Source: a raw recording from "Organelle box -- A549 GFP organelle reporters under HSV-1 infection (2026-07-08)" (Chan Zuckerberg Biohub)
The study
Live A549 human lung adenocarcinoma cells, each well carrying one GFP-tagged organelle marker, were left uninfected or infected with mCherry-tagged herpes simplex virus 1 (HSV-1) at MOI 3 and imaged on a spinning-disk confocal. For this marker the archive has 18 uninfected fields (wells A3, D3) and 32 infected fields (wells B3, C3).

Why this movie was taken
It is one control field in that collection, for comparison with infected wells; it was not chosen for what it shows. Four panels show one field. Top left: GFP-tagged TOMM70, mitochondrial outer membrane, maximum projection that may not span the whole cell depth. Top right: label-free phase, one plane. Bottom left: the virus's mCherry channel, one plane; no virus was added to this well. Bottom right: Hoechst (DNA), one plane. Seven frames, at 0, 3, 6, 9, 12, 15 and 18 h after virus was added to the infected wells; 0.351 µm per pixel. Cells can move, divide or detach unseen between frames. Fluorescence is shown at fixed contrast with gamma 0.7, and the brightest parts can saturate. Bleaching, drift and focus are not corrected. Fields of one well may overlap and are not independent replicates.

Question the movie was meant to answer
Without virus, what do the mitochondrial marker, nuclei, cell shape and cell number do over 18 h?

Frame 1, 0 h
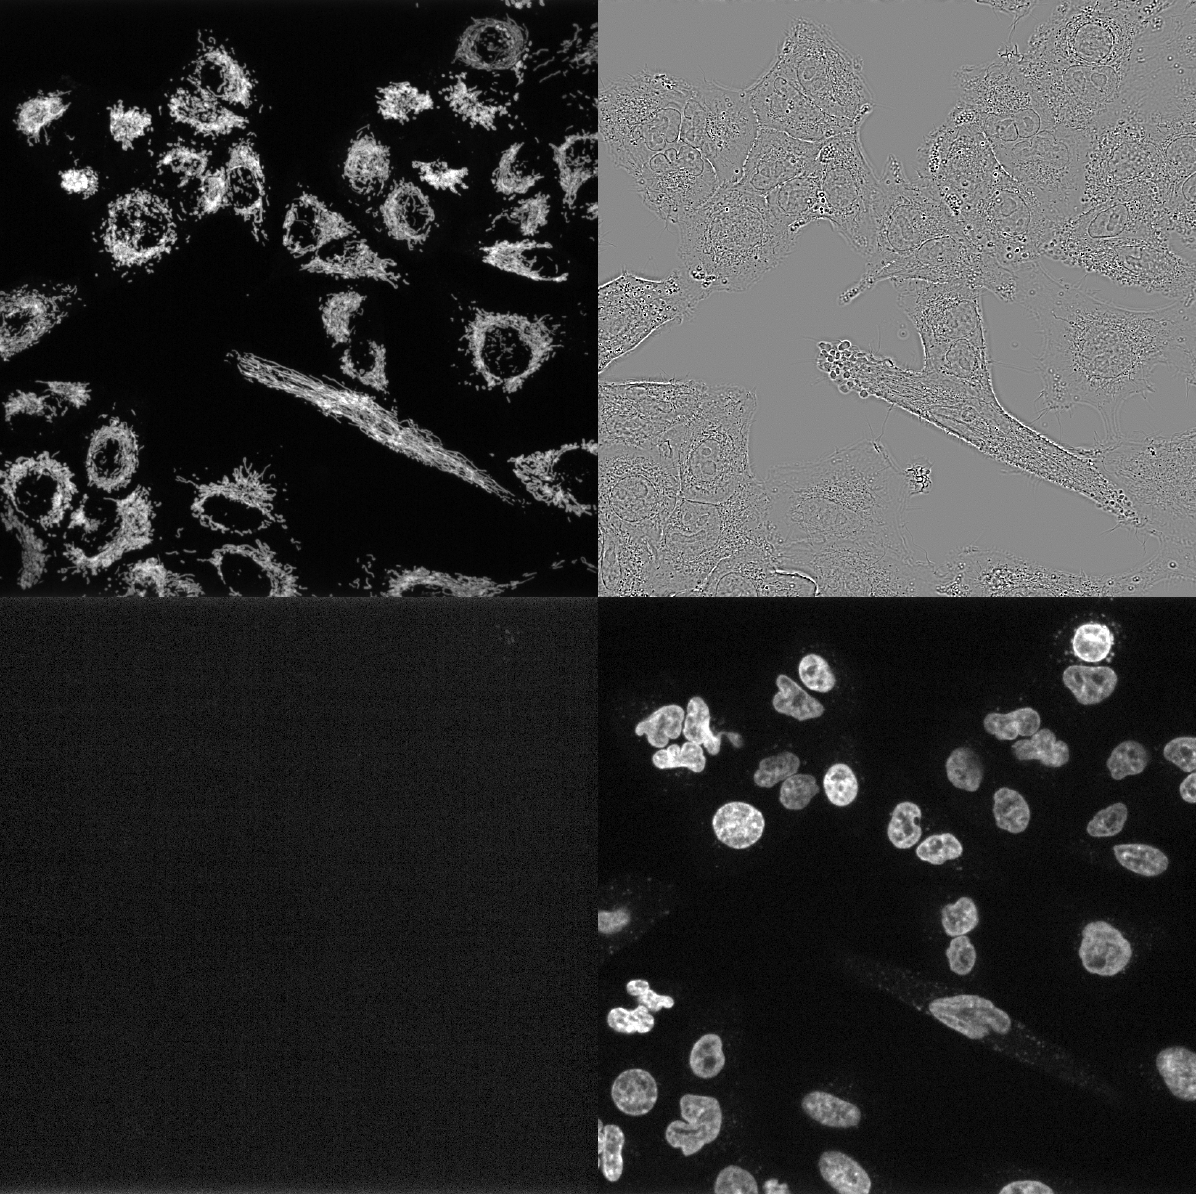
These A549 cells, a lung adenocarcinoma line with alveolar epithelial features, are followed here without virus to show what their mitochondria, nuclei and growth do on their own. TOMM70 is a receptor on the mitochondrial outer membrane that takes in precursor proteins made in the cytosol. Its GFP tag therefore outlines the organelle's shape but does not report membrane potential or respiration. Mitochondria constantly fuse, divide and travel along microtubules, so their layout follows the cytoskeleton and cell shape.

At 0 h most cells hold a tubular network wrapped around the nucleus, thinning into short separate tubules toward the edge. One long spindle-shaped cell instead stretches its mitochondria into parallel filaments along its axis, probably on aligned microtubules; round blebs or vesicles cluster at one of its ends. A few cells pack theirs into compact, bright clumps, which may reflect less spread or thicker cells.

The nuclei look interphase, with no clear metaphase or anaphase figures. Their varied sizes and lobed outlines fit an aneuploid tumour line, and close pairs may be recent sisters. Cells form loose islands with bare substrate between them, leaving room to spread and divide. The virus channel is essentially empty, apart from faint specks that are probably autofluorescence.

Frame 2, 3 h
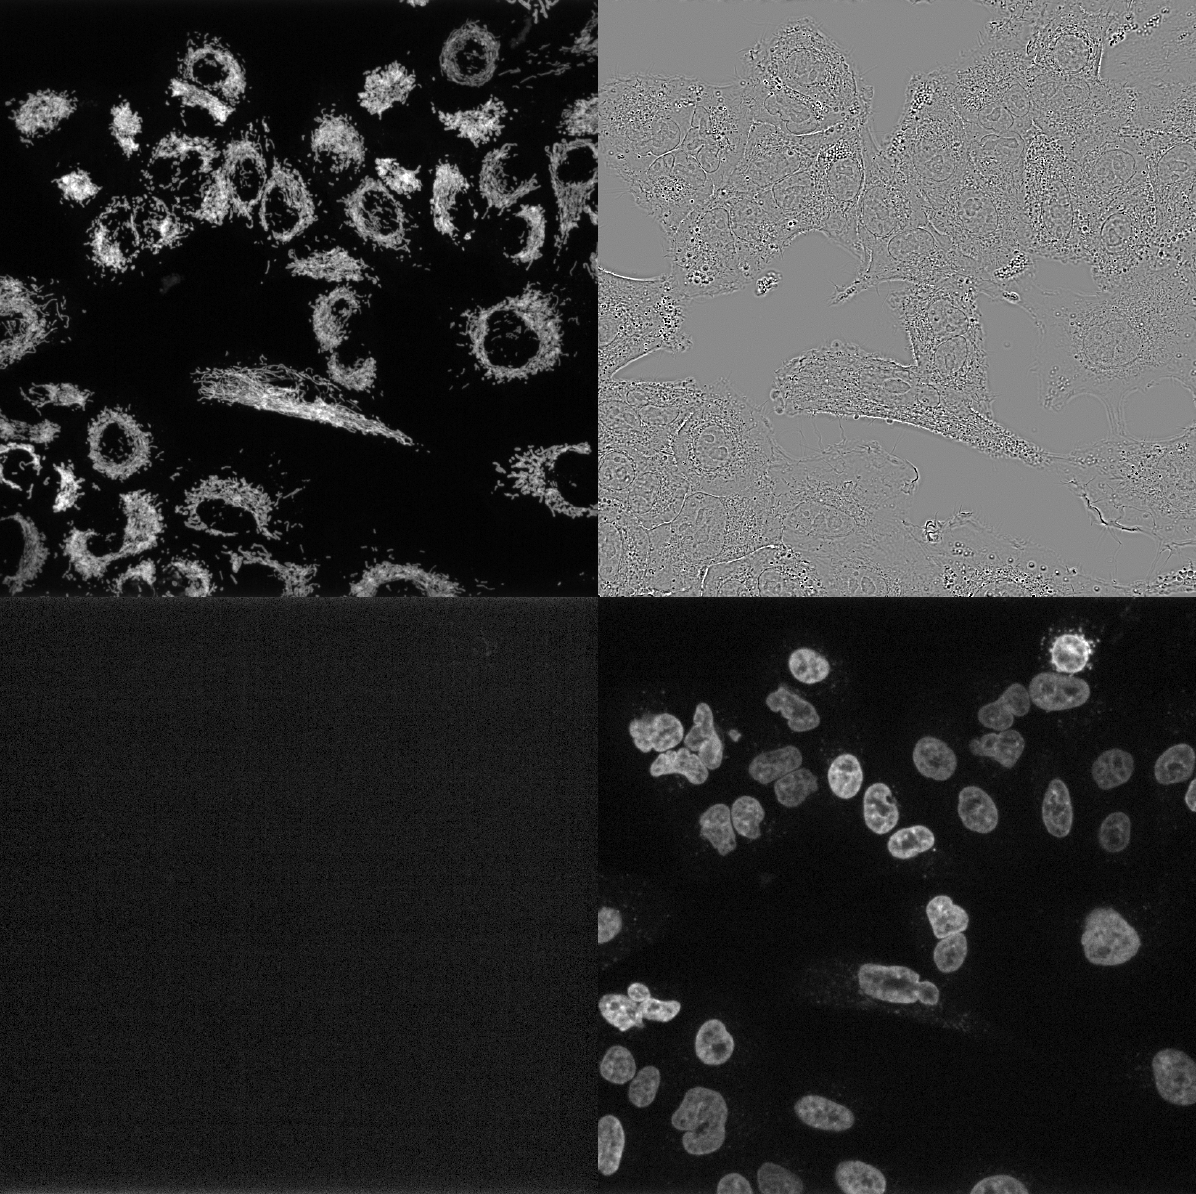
Two cells have divided, so this population is cycling without virus. In the upper-left island and near the lower-left edge, a large round nucleus inside a ring of mitochondria has been replaced by two smaller neighbouring nuclei, each with its own share of TOMM70-labelled organelles. Mitosis itself fell between frames. Those large nuclei were probably in late G2 or early prophase at 0 h. Mitochondria cannot form from scratch, so daughters must inherit them. In other cells mitotic fission and dispersal help share them out.

The spindle-shaped cell has crawled toward its formerly blebbed end, its nucleus advancing roughly 25 µm. A broad front replaces the blebs, and its mitochondria fan out there while converging at the narrow rear, probably following a reorganised microtubule array. Its nucleus now carries a small lobe, perhaps from mechanical deformation. Elsewhere mitochondria remain tubular and perinuclear, with no general collapse or fragmentation.

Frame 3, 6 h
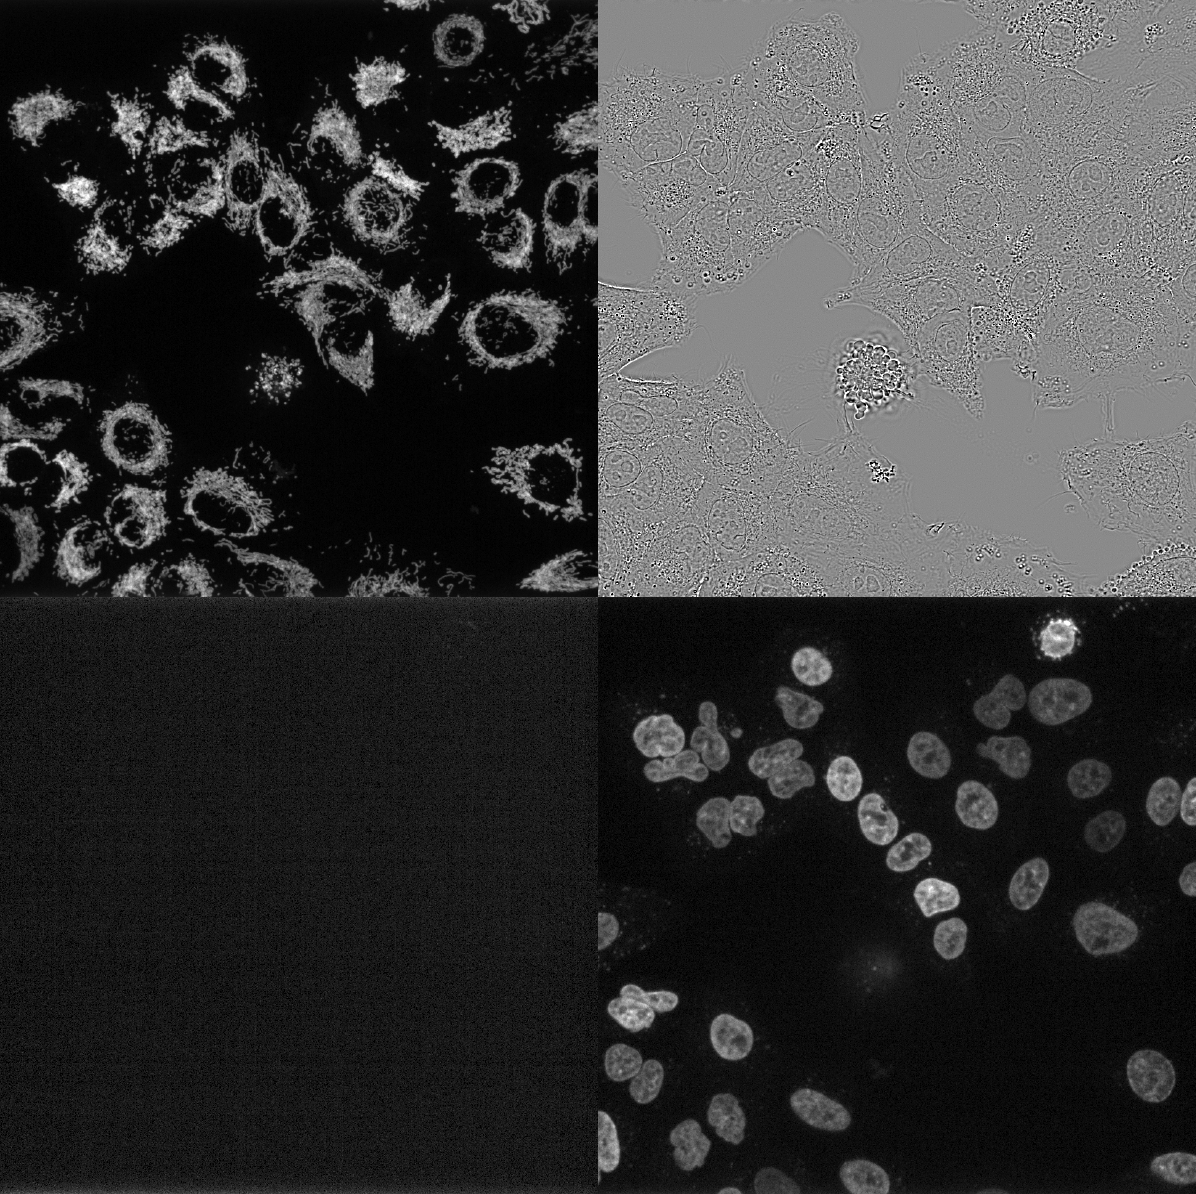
The migrating spindle cell has probably entered programmed death. Within about 10 µm of where its nucleus lay at 3 h, there is now a rounded body covered in blebs, and its long mitochondrial filaments have broken into scattered TOMM70-positive dots. In apoptosis, actomyosin contraction drives blebbing while mitochondria fragment, but caspase activity and membrane rupture are not measured here. Mitotic rounding is less likely given the heavy blebbing. Its Hoechst signal is only a faint blur, probably because the nucleus has risen out of the single focal plane, so chromatin condensation cannot be judged. The blebs at 0 h and nuclear lobe at 3 h may have been early stress rather than simple motility. With the virus channel still empty, this is background death.

Near the lower left, one large C-shaped nucleus has given way to two ragged ones, each with its own mitochondria. This is probably another division, since phase showed a single large nuclear outline at 3 h and new nuclei are often lobed, but two overlapping nuclei separating is not excluded. An elongated cell right of centre has probably crawled about 28 µm toward the gap. Most surviving cells keep tubular, perinuclear networks. At least one large upper-right cell instead holds short, thick mitochondria beside an intact nucleus, so network shape varies between interphase cells.

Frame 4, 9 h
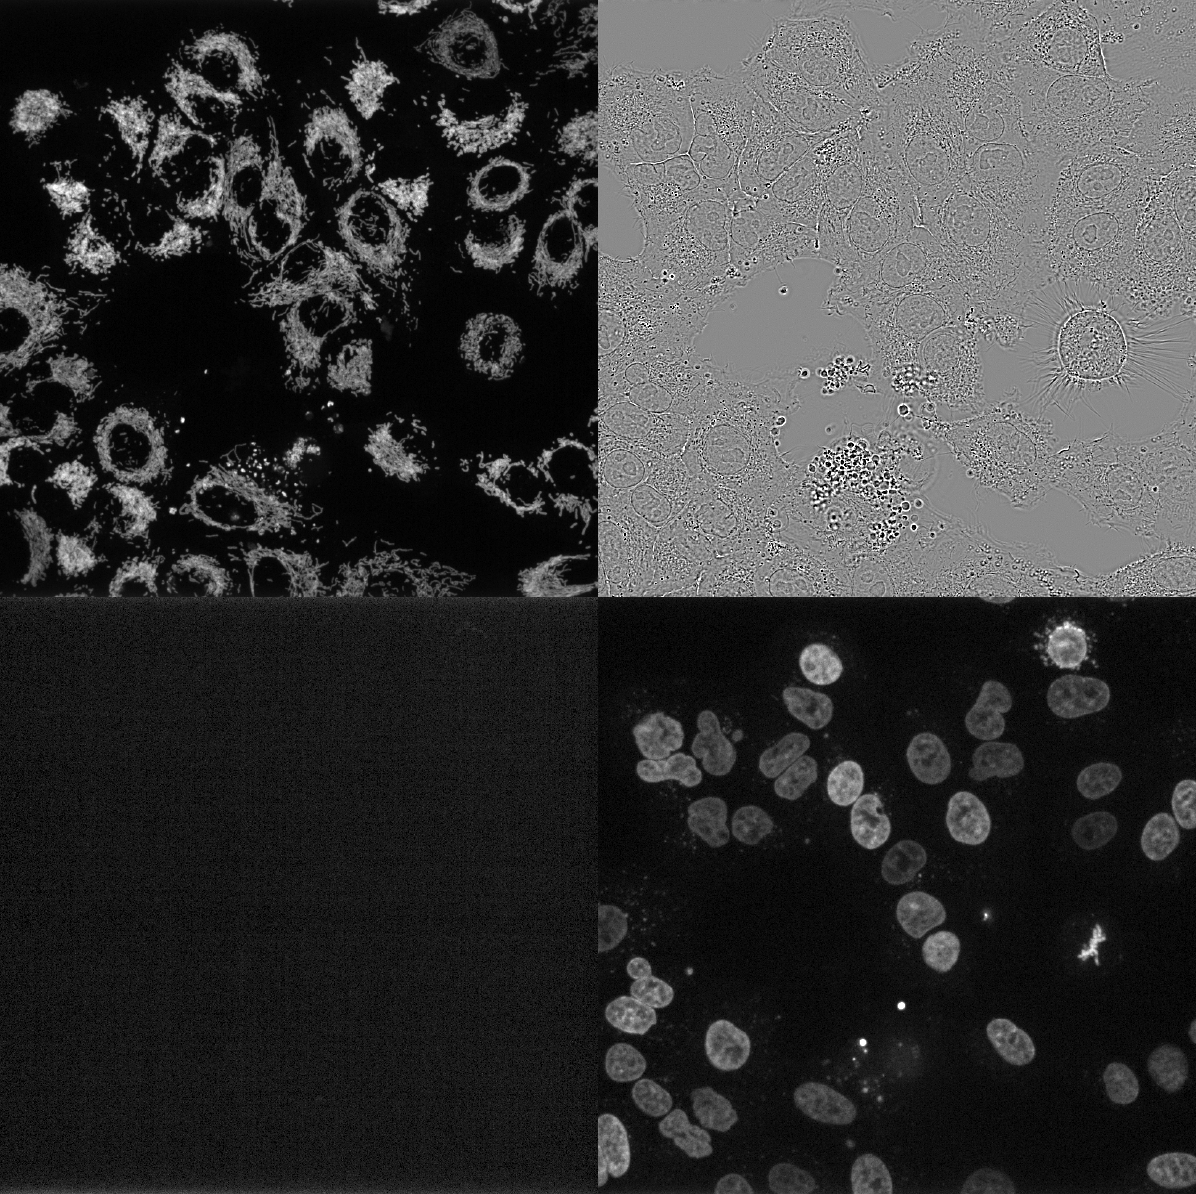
Division and death now run side by side in this virus-free population. The large flat cell right of centre has entered mitosis: its nucleus has become a condensed, ragged chromosome plate, probably in late prometaphase or near metaphase. The cell has rounded up, leaving retraction fibres that keep it anchored to the substrate. Its TOMM70-labelled mitochondria are now short pieces ringing a clear centre, consistent with mitotic fission (in other cells driven by CDK1 acting on Drp1) and exclusion from the spindle region.

The blebbing cell has broken into vesicles, many lying over or beside a neighbour roughly 30 µm away, with compact TOMM70-positive dots and small, intense Hoechst spots. This strengthens the case for apoptosis, in a cell that has largely lost its hold on the substrate; whether the neighbour engulfs the fragments is unresolved. That neighbour keeps a tubular network.

Near the lower right, two smaller nuclei replace one large one, probably after division. The elongated migrating cell has probably moved roughly 55 µm further into the gap, though its path was not seen.

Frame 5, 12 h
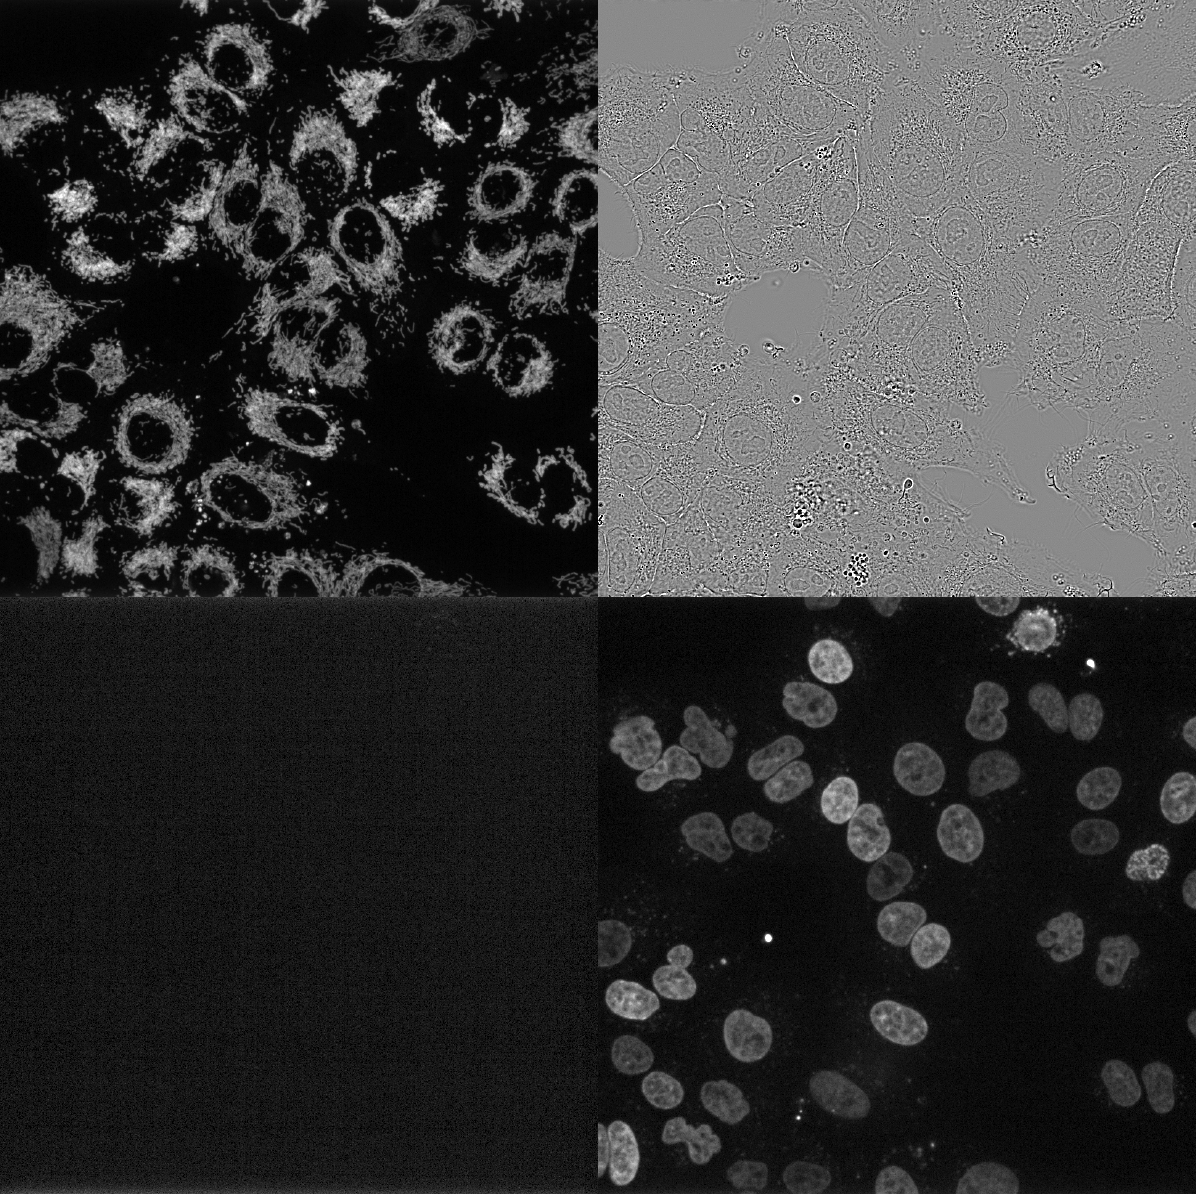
The cell caught near metaphase at 9 h has completed division. Two nuclei with irregular, lobed outlines have replaced the plate, as is common when envelopes re-form around newly separated chromosomes. Both daughters have flattened again and inherited TOMM70-labelled mitochondria, which now surround each nucleus as short tubules, consistent with fission easing after mitosis.

Near the upper right, two adjacent nuclei replace one large one, with mitochondria on their outer flanks, so this is probably another division. Below them near the edge, a nucleus has acquired coarse, patchy chromatin while its mitochondria remain tubular. It may be in prophase.

The elongated migrating cell has probably crawled about 40 µm back toward the central cells, leaving a thin tail pointing the opposite way, as expected if its rear detaches slowly. The central gap has narrowed as cells spread. Fewer apoptotic fragments remain, through detachment, degradation or uptake, and the neighbour beneath them keeps an intact tubular network. The virus channel stays empty.

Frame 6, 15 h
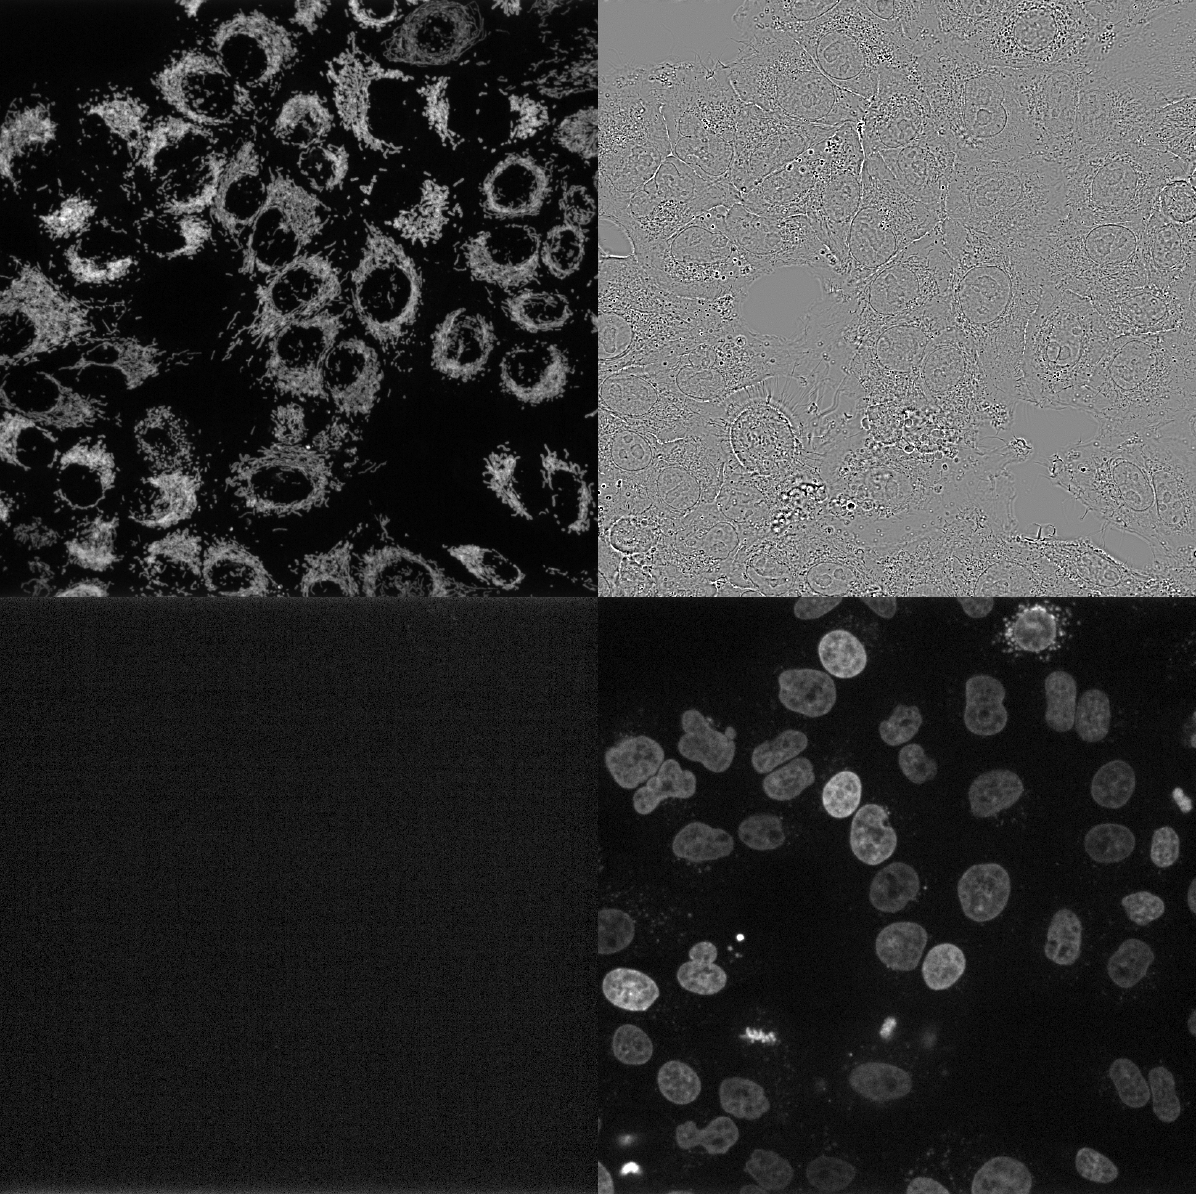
Cell division dominates this interval: four cells are in mitosis at once, with no virus signal. The cell with the round mitochondrial ring at lower left, and another near the right edge, have rounded up around condensed plates, probably at metaphase. The lower-left cell is held by retraction fibres, and its TOMM70-labelled mitochondria are short, scattered pieces around the spindle region. The edge cell's mitochondria are short, partly curved tubules, so mitotic fragmentation is not equally complete in every cell.

The formerly elongated migrating cell is probably in late anaphase or telophase: one compact chromosome mass is sharp, a second blurred mass about 15 µm away lies outside the focal plane, and the mitochondria form two clusters. Its surface blebbing fits cortical contraction during cytokinesis rather than death, although apoptotic vesicles from nearby may lie on it. A lower-left edge cell likewise shows paired chromatin masses about 10 µm apart.

The patchy nucleus at right has become two, supporting the prophase reading, and an upper-central cell has also divided. The 9 h plate's daughters now have smoother nuclei. Most TOMM70-positive apoptotic dots have disappeared, although vesicles persist. Most interphase networks remain tubular, but one large cell right of the upper centre holds short, thick mitochondria beside an intact nucleus.

